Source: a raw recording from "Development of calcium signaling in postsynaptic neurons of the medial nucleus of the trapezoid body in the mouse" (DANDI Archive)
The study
Neurons of the medial nucleus of the trapezoid body (MNTB), an auditory brainstem relay, are each driven by a giant glutamatergic synapse, the calyx of Held. The authors image calcium in brainstem slices from mice aged one day to three weeks, spanning hearing onset at about day 12, while giving transmitter receptor agonists or trains of electrical stimuli.

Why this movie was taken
It is one of many recordings made to compare calcium signalling through different receptors across ages; nobody chose it for what it shows. The slice is from a female mouse at postnatal day 7, and NMDA, agonist of NMDA-type glutamate receptors, is applied; time and dose are not stored. Widefield fluorescence of GCaMP (brighter when calcium rises). Left: fluorescence, fixed contrast, not bleach-corrected. Right: dF/F against the first 40 s, roughly bleach-corrected, black -14.6%, dark grey no change, white +43.7%. Motion is not corrected: paired light and dark edges suggest tissue movement, slowly darkening cells may be bleaching, and bands or uniform shifts may be optical. Every second raw frame, pixels binned 4x4; 100 frames, about 6 s apart, 0 to 594.4 s. Scale not recorded; the view may be rotated or mirrored.

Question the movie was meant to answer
Does calcium in MNTB neurons change when NMDA is applied at this age, and if so when, where and for how long?

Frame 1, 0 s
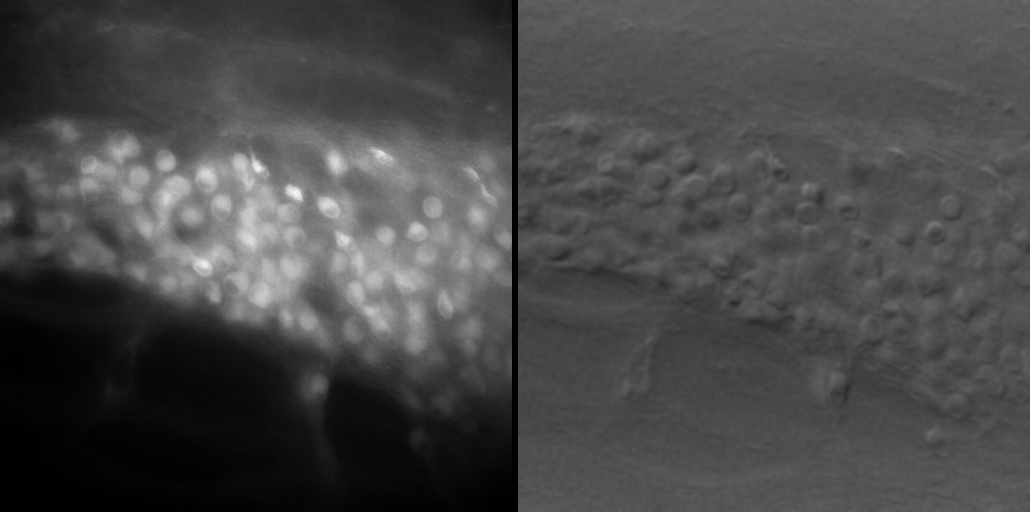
The slice holds a compact band of MNTB principal neurons, round cell bodies packed side by side and expressing GCaMP, bordered by much dimmer tissue with a few scattered labelled cells and processes. From other work, each neuron is driven mainly by one calyx of Held, whose glutamate opens fast AMPA receptors and slower, calcium-permeable NMDA receptors. At postnatal day 7, before hearing onset, NMDA receptor currents in these neurons are typically large, and they shrink as the synapse matures. Bath NMDA bypasses the calyx and asks how much calcium the receptors can admit; magnesium block at rest should limit this unless the cells depolarize, which would also recruit voltage-gated calcium channels.

For now the neurons appear to be at baseline: dF/F is close to no change across the nucleus, and the thin light and dark rims around somata fit slight tissue movement rather than calcium entry. Many cells show a brighter rim around a dimmer centre, probably indicator largely kept out of the nucleus. A few small or irregular cells are much brighter, which could mean stronger expression, raised resting calcium or slicing damage; one frame cannot separate these. Nothing here yet indicates an NMDA response.

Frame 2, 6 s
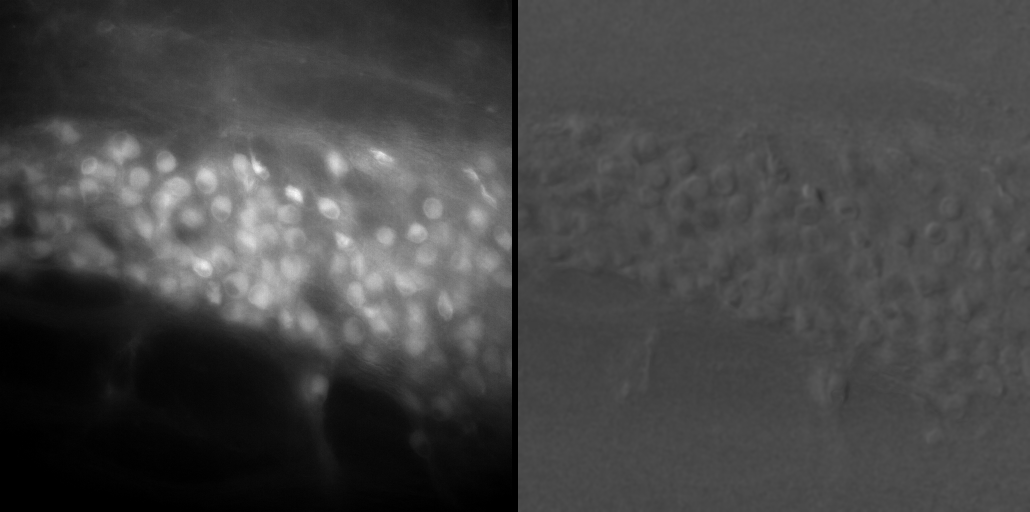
The MNTB neurons stay at resting calcium over these six seconds: no soma brightens in the fluorescence, and dF/F remains near no change across the nucleus. The light and dark rims around cell bodies have faded, both in the neurons and along the process in the dim tissue beside the nucleus. A change shared by unrelated structures fits the slice settling toward its average baseline position better than calcium moving in or out of cells.

The few very bright cells keep their brightness, so they show no transient here, though steady signal still cannot separate strong expression from chronically raised calcium. Spontaneous activity occurs in the auditory brainstem before hearing onset, but none is evident at this sampling, and brief events between frames could be missed. Because this interval lies inside the reference window, near-zero dF/F says only that calcium is steady, not that it is low.

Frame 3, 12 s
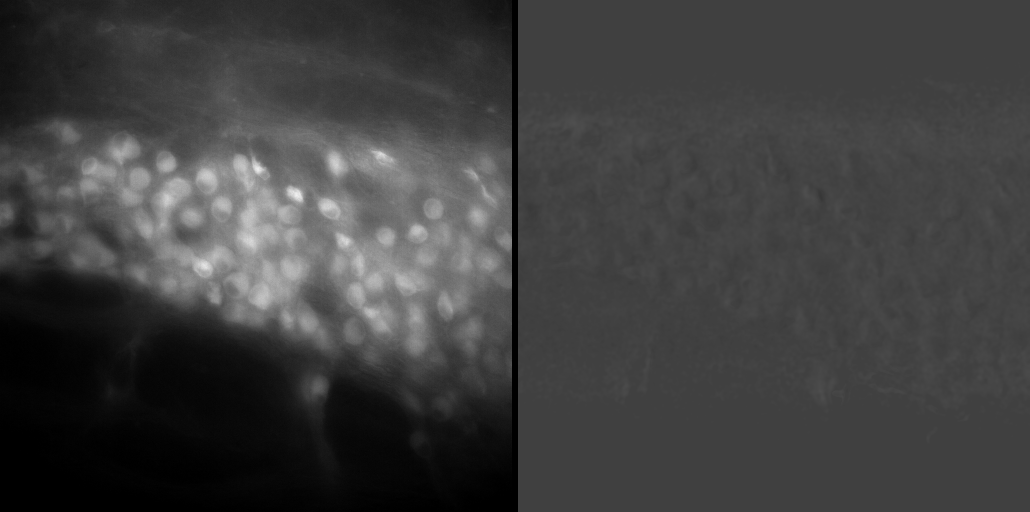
The MNTB neurons remain at resting calcium, with no soma, process or patch of the nucleus brightening by 12 s. The light and dark rims still visible around many somata at 6 s have now almost gone. They fade in neurons and in the sparse processes outside the nucleus alike, which supports the slice settling rather than any cell handling calcium. The slight, even fall in dF/F extends into the nearly cell-free tissue, so it is probably optical or left over from bleach correction, not calcium being cleared from the neurons.

The very bright small cells also hold steady, giving no sign of a transient. If NMDA has already reached the tissue, it is not yet opening enough receptors to raise somatic calcium detectably. More simply, it has probably not arrived, but the application time is unknown and this quiet baseline cannot decide between the two.

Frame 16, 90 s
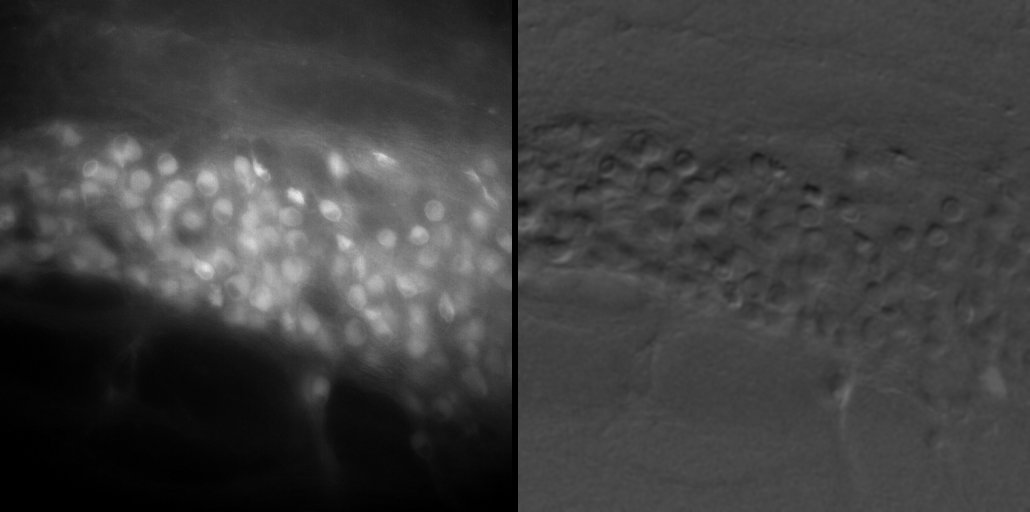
The MNTB population still shows no shared calcium response by 90 s. From about 48 s, somata gain a dark edge on one side and a light edge on the other, in the same direction across much of the nucleus, and the pairs strengthen steadily. That pattern means the tissue is drifting relative to its baseline position. When each neuron is followed as it moves, its fluorescence stays within about 1% of baseline, so calcium is not filling the cells and the indicator is hardly bleaching.

One dim cell at the far margin of the nucleus differs: by 66 s its whole body brightens modestly, without a dark partner edge, and by 90 s it stands about 4-5% above its surroundings. Its outline sharpens as it brightens, so the same slow movement may be bringing it into focus; sustained calcium entry in a single cell, spontaneous or an early response to NMDA, remains possible. The isolated cell and its process in the dim tissue also show light and dark edges, which drift explains. One candidate cell does not establish that NMDA has reached the nucleus.

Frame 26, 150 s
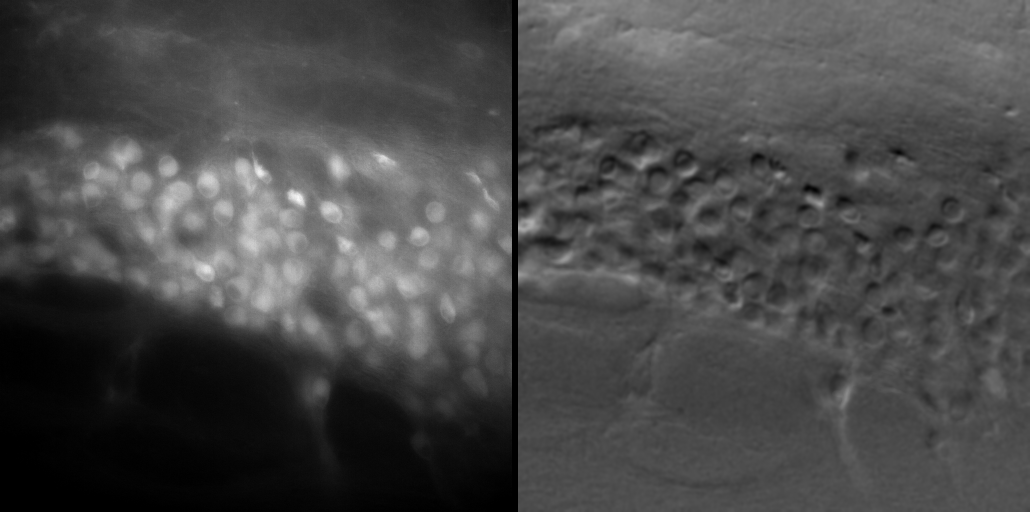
The tissue bordering one side of the MNTB brightens between 138 and 150 s, ahead of the principal neurons. The change is diffuse, strongest in patches well away from the nucleus, and it appears in raw fluorescence. Along the strip beside the nucleus it reaches about 6% above baseline by 150 s. The brightness of this side flickers from frame to frame, but this step is larger than the flicker and has its own patchy pattern. It is probably the first sign of NMDA, opening receptors on dimly labelled cells and neuropil there, either because the drug arrives from that side or because those cells are more sensitive.

Within the nucleus, drift continues and its dark and light edges hide a very faint rise: followed as they move, somata and the spaces between them are both about 1.5-2% above baseline at 150 s, most at the end that lies on one side. That could be the start of calcium entry or light scattered from the border, and one frame cannot separate them. The candidate cell at the far margin keeps its raised brightness with no further step, so it does not mark NMDA's arrival.

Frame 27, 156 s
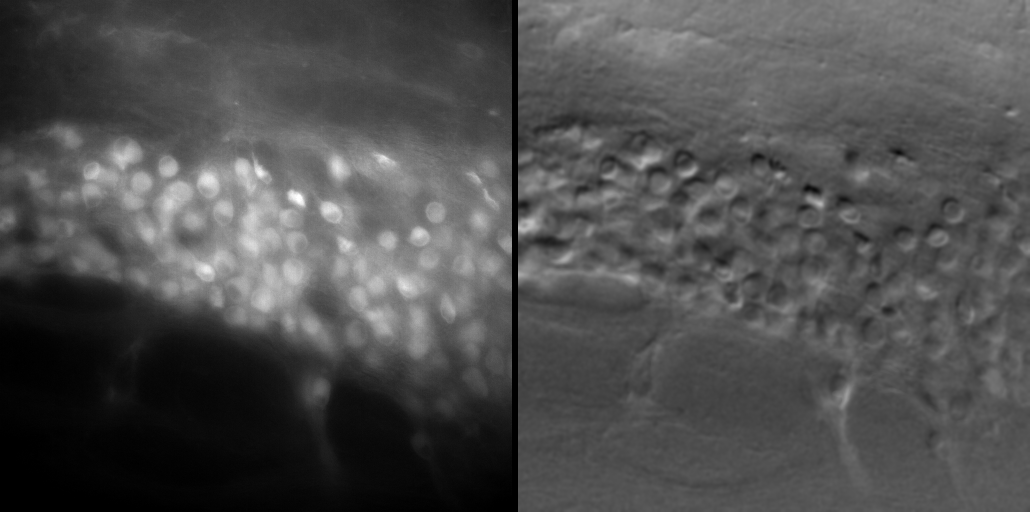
MNTB principal neurons are now clearly taking up calcium, the first unmistakable shared rise within the nucleus. Between 150 and 156 s the mean fluorescence of the nucleus climbs from about 2% to 5% above baseline, and somata and the neuropil between them rise together. The rise is strongest toward one end of the nucleus, about 7% there against 4-5% elsewhere. The dark drift edges barely change, so movement does not explain cell bodies filling in. The nearly unlabelled tissue on the opposite side changes by less than 1%, which argues against a uniform optical shift.

The bordering tissue that brightened first stays raised, which strengthens the earlier suggestion that NMDA was arriving there, probably reaching the neurons a few seconds later. Calcium probably enters through NMDA receptors, with voltage-gated channels adding to it as cells depolarize; this recording cannot separate the two routes. The response is uneven at this moment: most somata have risen by more than 3%, while others lag, perhaps because they lie deeper, receive the drug later or have fewer receptors.

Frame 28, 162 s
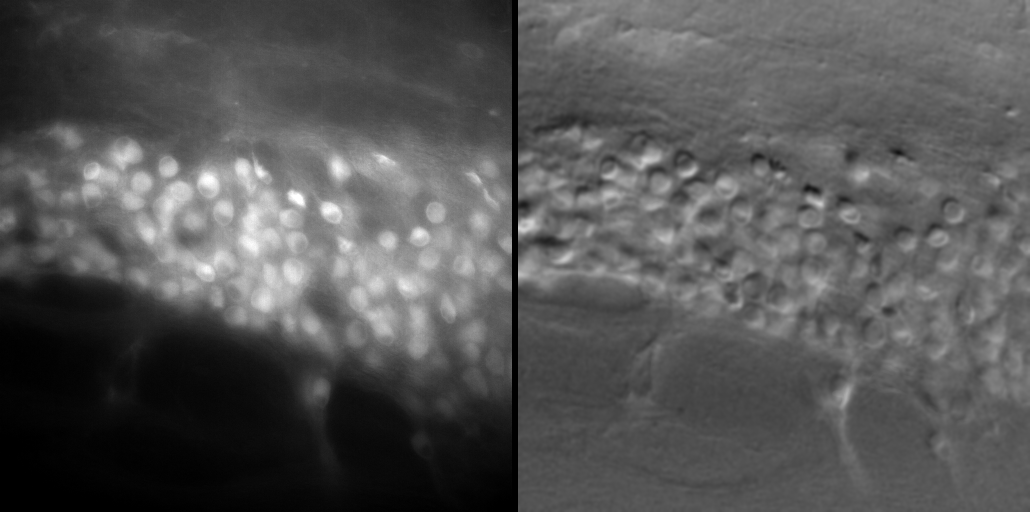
The MNTB neurons keep loading with calcium, and the rise has doubled in six seconds, from about 5% to 10% above baseline. It now involves the whole population: every soma that could be followed has risen by more than 3%, most by 9-13%, and the neuropil between them follows, though widefield blur from deeper cells probably adds to that haze. The drift edges hardly change and the nearly cell-free tissue on the far side stays almost flat, so calcium entry explains the rise better than movement or an optical shift.

The end that responded first is still slightly ahead, but the rest of the nucleus has gained more in this step and nearly caught up. A climb sweeping the nucleus within about two frames fits NMDA washing in and opening receptors, with depolarization probably easing magnesium block and making the rise steep. The somata that still look dark inside owe this largely to drift against their baseline position. The bordering tissue gains less than 1%, as expected if it was reached earlier and is already near its plateau.

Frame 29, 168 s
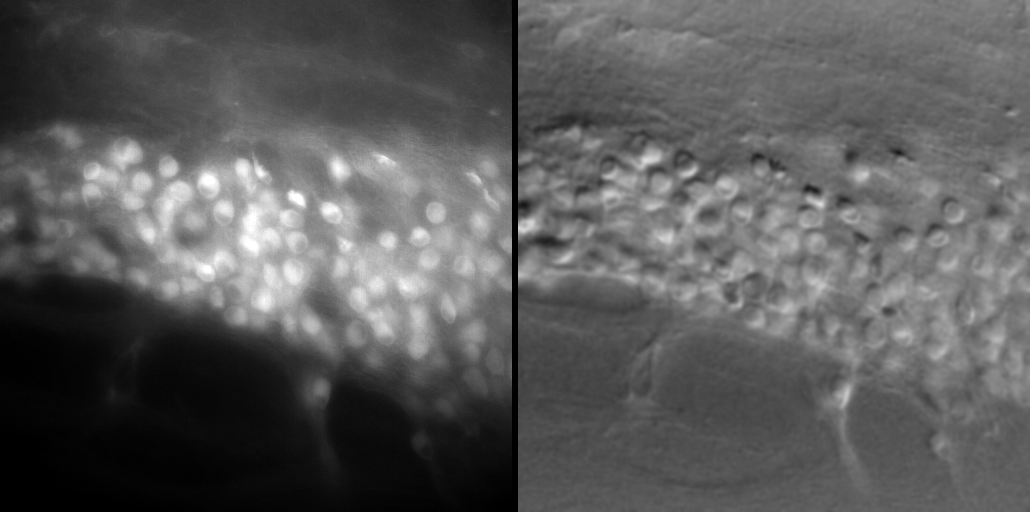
Calcium is still climbing in the MNTB neurons, from about 10% to 14% above baseline in six seconds, so entry through NMDA receptors, probably helped by depolarization and voltage-gated calcium channels, still exceeds pumping and buffering. Somata and the haze between them rise together, their dark drift edges stay almost unchanged, and the nearly cell-free tissue beyond the nucleus remains close to baseline.

The front of the response has moved on: the end that responded first gains only about 1% in this step and is levelling off, while the middle and the opposite end gain 3-4%. That delay of a few seconds from end to end fits a drug soaking across the slice, although cells driving one another cannot be excluded at 6 s sampling. Tracked somata now range from about 6% to 23% above baseline, so neighbours differ in how much calcium they admit or in how far they lie from focus. The isolated cell outside the nucleus joins in: flat until about 144 s, it has now risen by about 10%, slightly more than the dim tissue around it.

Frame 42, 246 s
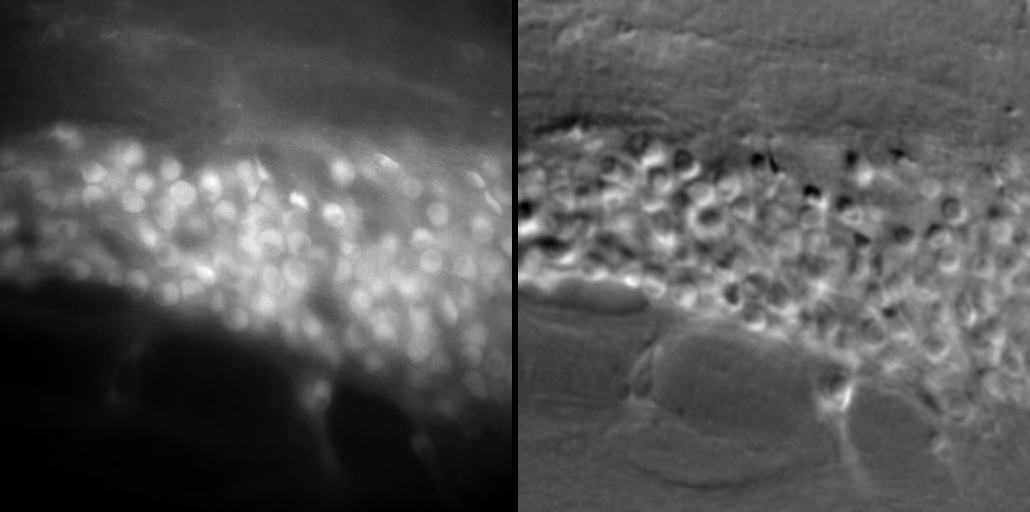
The MNTB neurons reach their calcium peak and begin to come down. Mean fluorescence of the nucleus stays on a plateau of about 14-16% above baseline from 168 s, peaks near 210 s, and then falls to about 12% by 246 s. At the plateau, entry through NMDA receptors is roughly matched by extrusion and buffering; the fall means that balance has tipped, through receptor desensitization, calcium-dependent inactivation, stronger pumping or the drug beginning to wash out. The nearly cell-free tissue dims by only about 1% and bleaching was negligible before the response, so the fall is probably mostly calcium.

The fall looks uneven because focus is changing too. Somata drop from about 15% to 10%, while the gaps between them drop only from 16% to 13%, and cell outlines soften. Defocus spills light from sharp somata into the gaps, so the darkening of soma interiors exaggerates their loss of calcium, and the pale gaps do not mean that neuropil is gaining it. NMDA-driven sodium, chloride and water entry swells neurons in other preparations (PMC3758302 in cultured cortical neurons) and could blur a slice this way, but the sideways drift goes on at the same rate as before the response, so simple slice movement may suffice.

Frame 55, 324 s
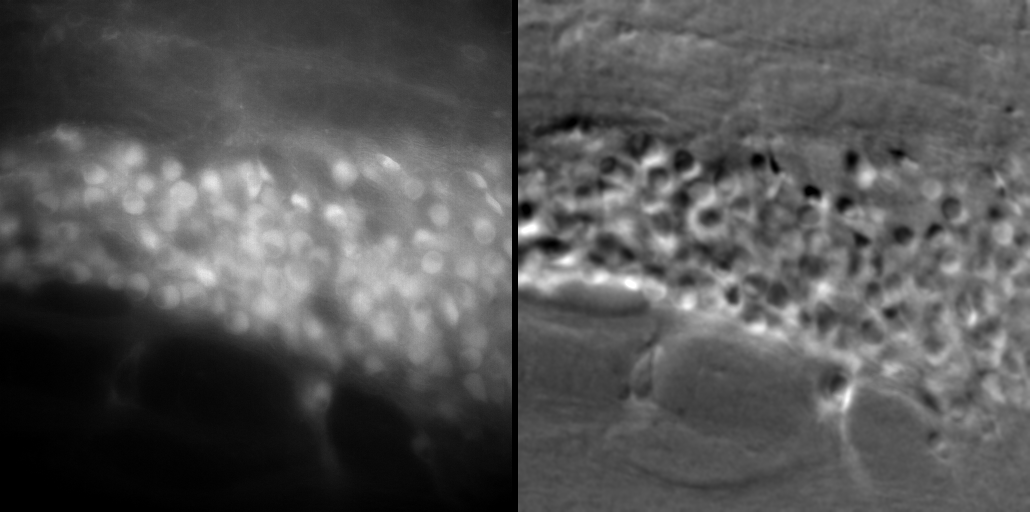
The MNTB neurons slowly lose calcium over these 78 s, the first part of a recovery. Mean fluorescence of the nucleus falls from about 12% to 10% above baseline, with somata dropping from about 10% to 6% and the gaps between them from 13% to 12%. The nearly cell-free tissue does not fall with them, so this is not a general dimming, and light moving from blurred somata into gaps could not by itself lower the average of the whole nucleus. Extrusion therefore probably now exceeds entry by a small margin, with NMDA receptors still partly active; some bleaching may add to the fall.

The cell bodies blur further, so defocus or continued tissue movement exaggerates the dark soma interiors and keeps the gaps and the margin facing the nearly cell-free tissue light. A few somata toward one end lighten across the cell body; they may still be admitting calcium, but could equally have come into better focus. The brief dip near 312 s is strongest in the bordering and cell-free tissue, barely touches the nucleus and is gone by 324 s, so it is optical.

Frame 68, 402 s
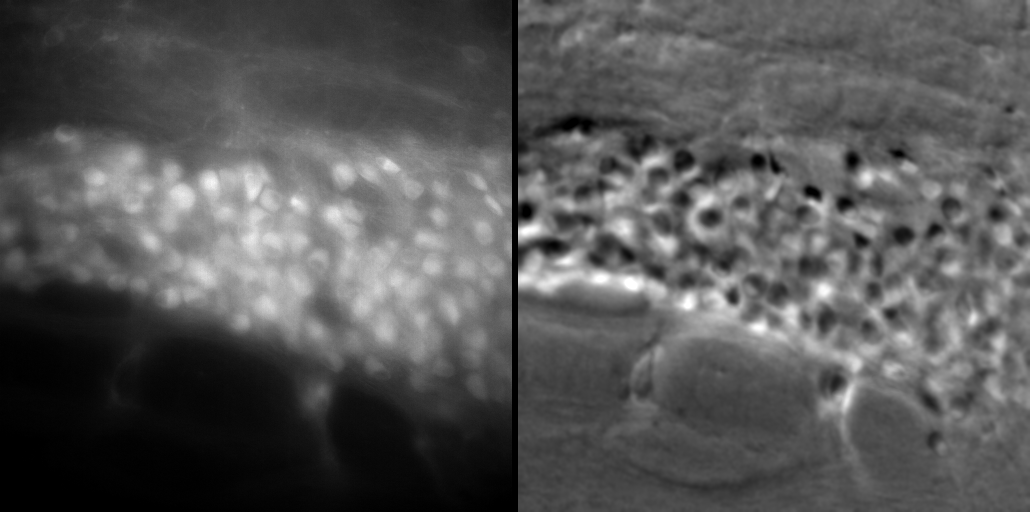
Recovery of the MNTB neurons continues and is then interrupted. The nucleus falls from about 10% above baseline at 324 s to 8% by 360-372 s, as pumping continues to outpace entry, and then brightens again to about 11% at 396-402 s. This rebound is shared by somata, the gaps between them and the bordering tissue, and it is weakly visible in nearly cell-free tissue.

Two readings remain. The population may have admitted calcium again, for example through a burst of network activity or a change in drug concentration. But brightening is spread more evenly between dim and bright tissue than the first NMDA rise was, and it comes while the steady sideways drift pauses and slightly reverses. A mechanical or optical change, such as a shift in bath level or focus, is therefore at least as likely as renewed calcium entry.

Beneath it, soma interiors keep their sharply outlined dark discs in the middle of the nucleus, while the gaps and the margin facing the cell-free tissue stay light. That pattern comes largely from cells having moved out of their baseline position and focus, and should not be read as somatic calcium below rest.

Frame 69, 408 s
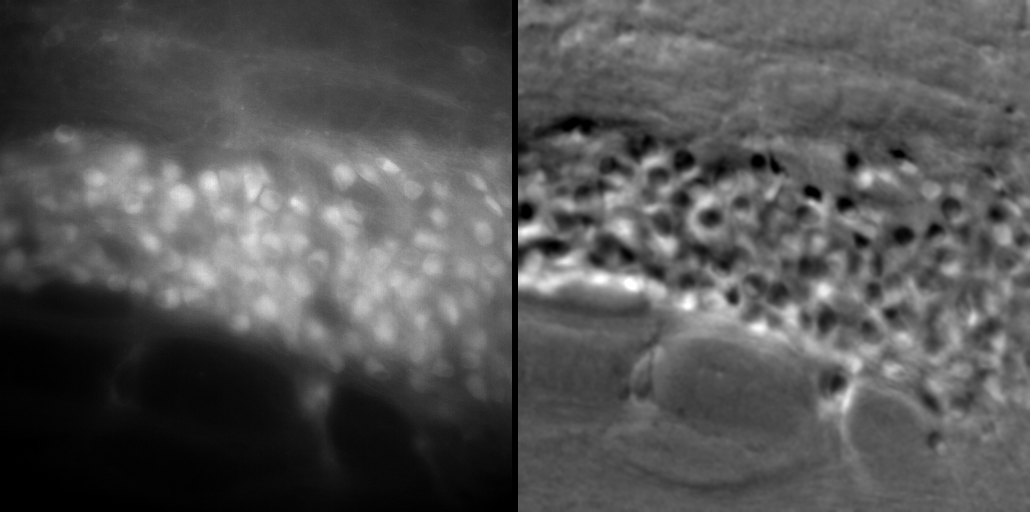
The brightening of the MNTB that built up before 402 s collapses in a single step: between 402 and 408 s the nucleus falls from about 11% to 8% above baseline. Somata and the gaps between them drop by the same amount, about 3%, so this is not light shifting from one to the other through defocus. The bordering and nearly cell-free tissue dim a little too, although a band at the outer edge of the border lightens, which is flicker.

The slice also makes a quicker sideways move in this step than during its usual slow drift. A fall this abrupt, equal in cells and neuropil and coinciding with movement, is more easily explained by a mechanical or optical change than by pumps clearing calcium from a whole nucleus in six seconds. A synchronous end to a bout of calcium entry cannot be excluded. The same somata stay dark and the same gaps light, so no individual cell stands out as the source.

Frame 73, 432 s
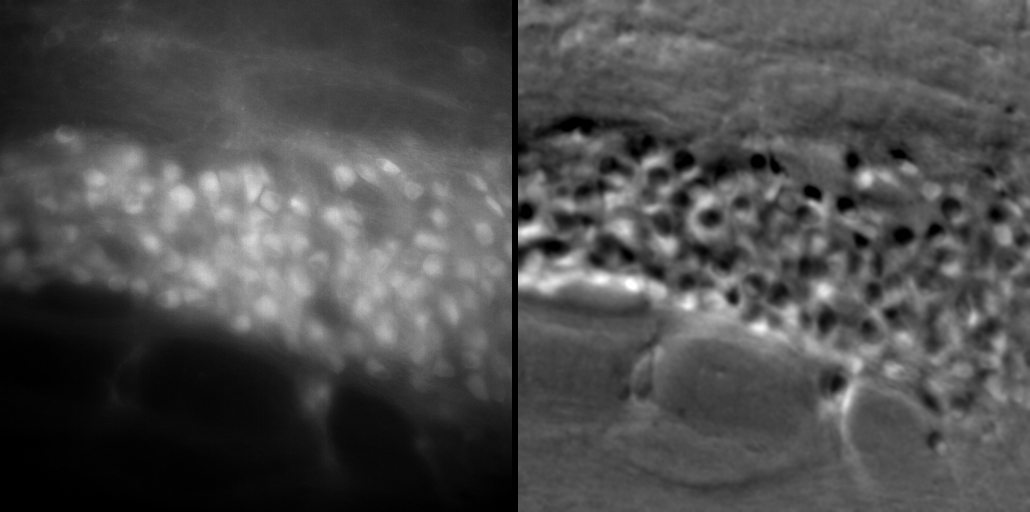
The MNTB neurons keep losing fluorescence between 408 and 432 s, falling from about 8% to under 5% above baseline. Most of the fall comes by 420 s and then slows. Somata and the gaps between them fall by the same amount, about 3%, so calcium is probably leaving cells and neuropil together, or the optical change that began at the previous step is still settling. The nearly unlabelled tissue dims by about 1% and the bordering tissue by about 2%, which supports some optical share. The loss is greater where there is more indicator, so it does not settle the point.

More than four minutes after the shared rise began, the nucleus has lost more than two thirds of its peak signal. That fits NMDA washing out or its receptors desensitizing while pumps and exchangers restore calcium. The same somata stay dark, the few light cell bodies toward one end stay comparatively bright, and the slice goes on drifting slowly, so single cells still cannot be compared fairly with their starting state.

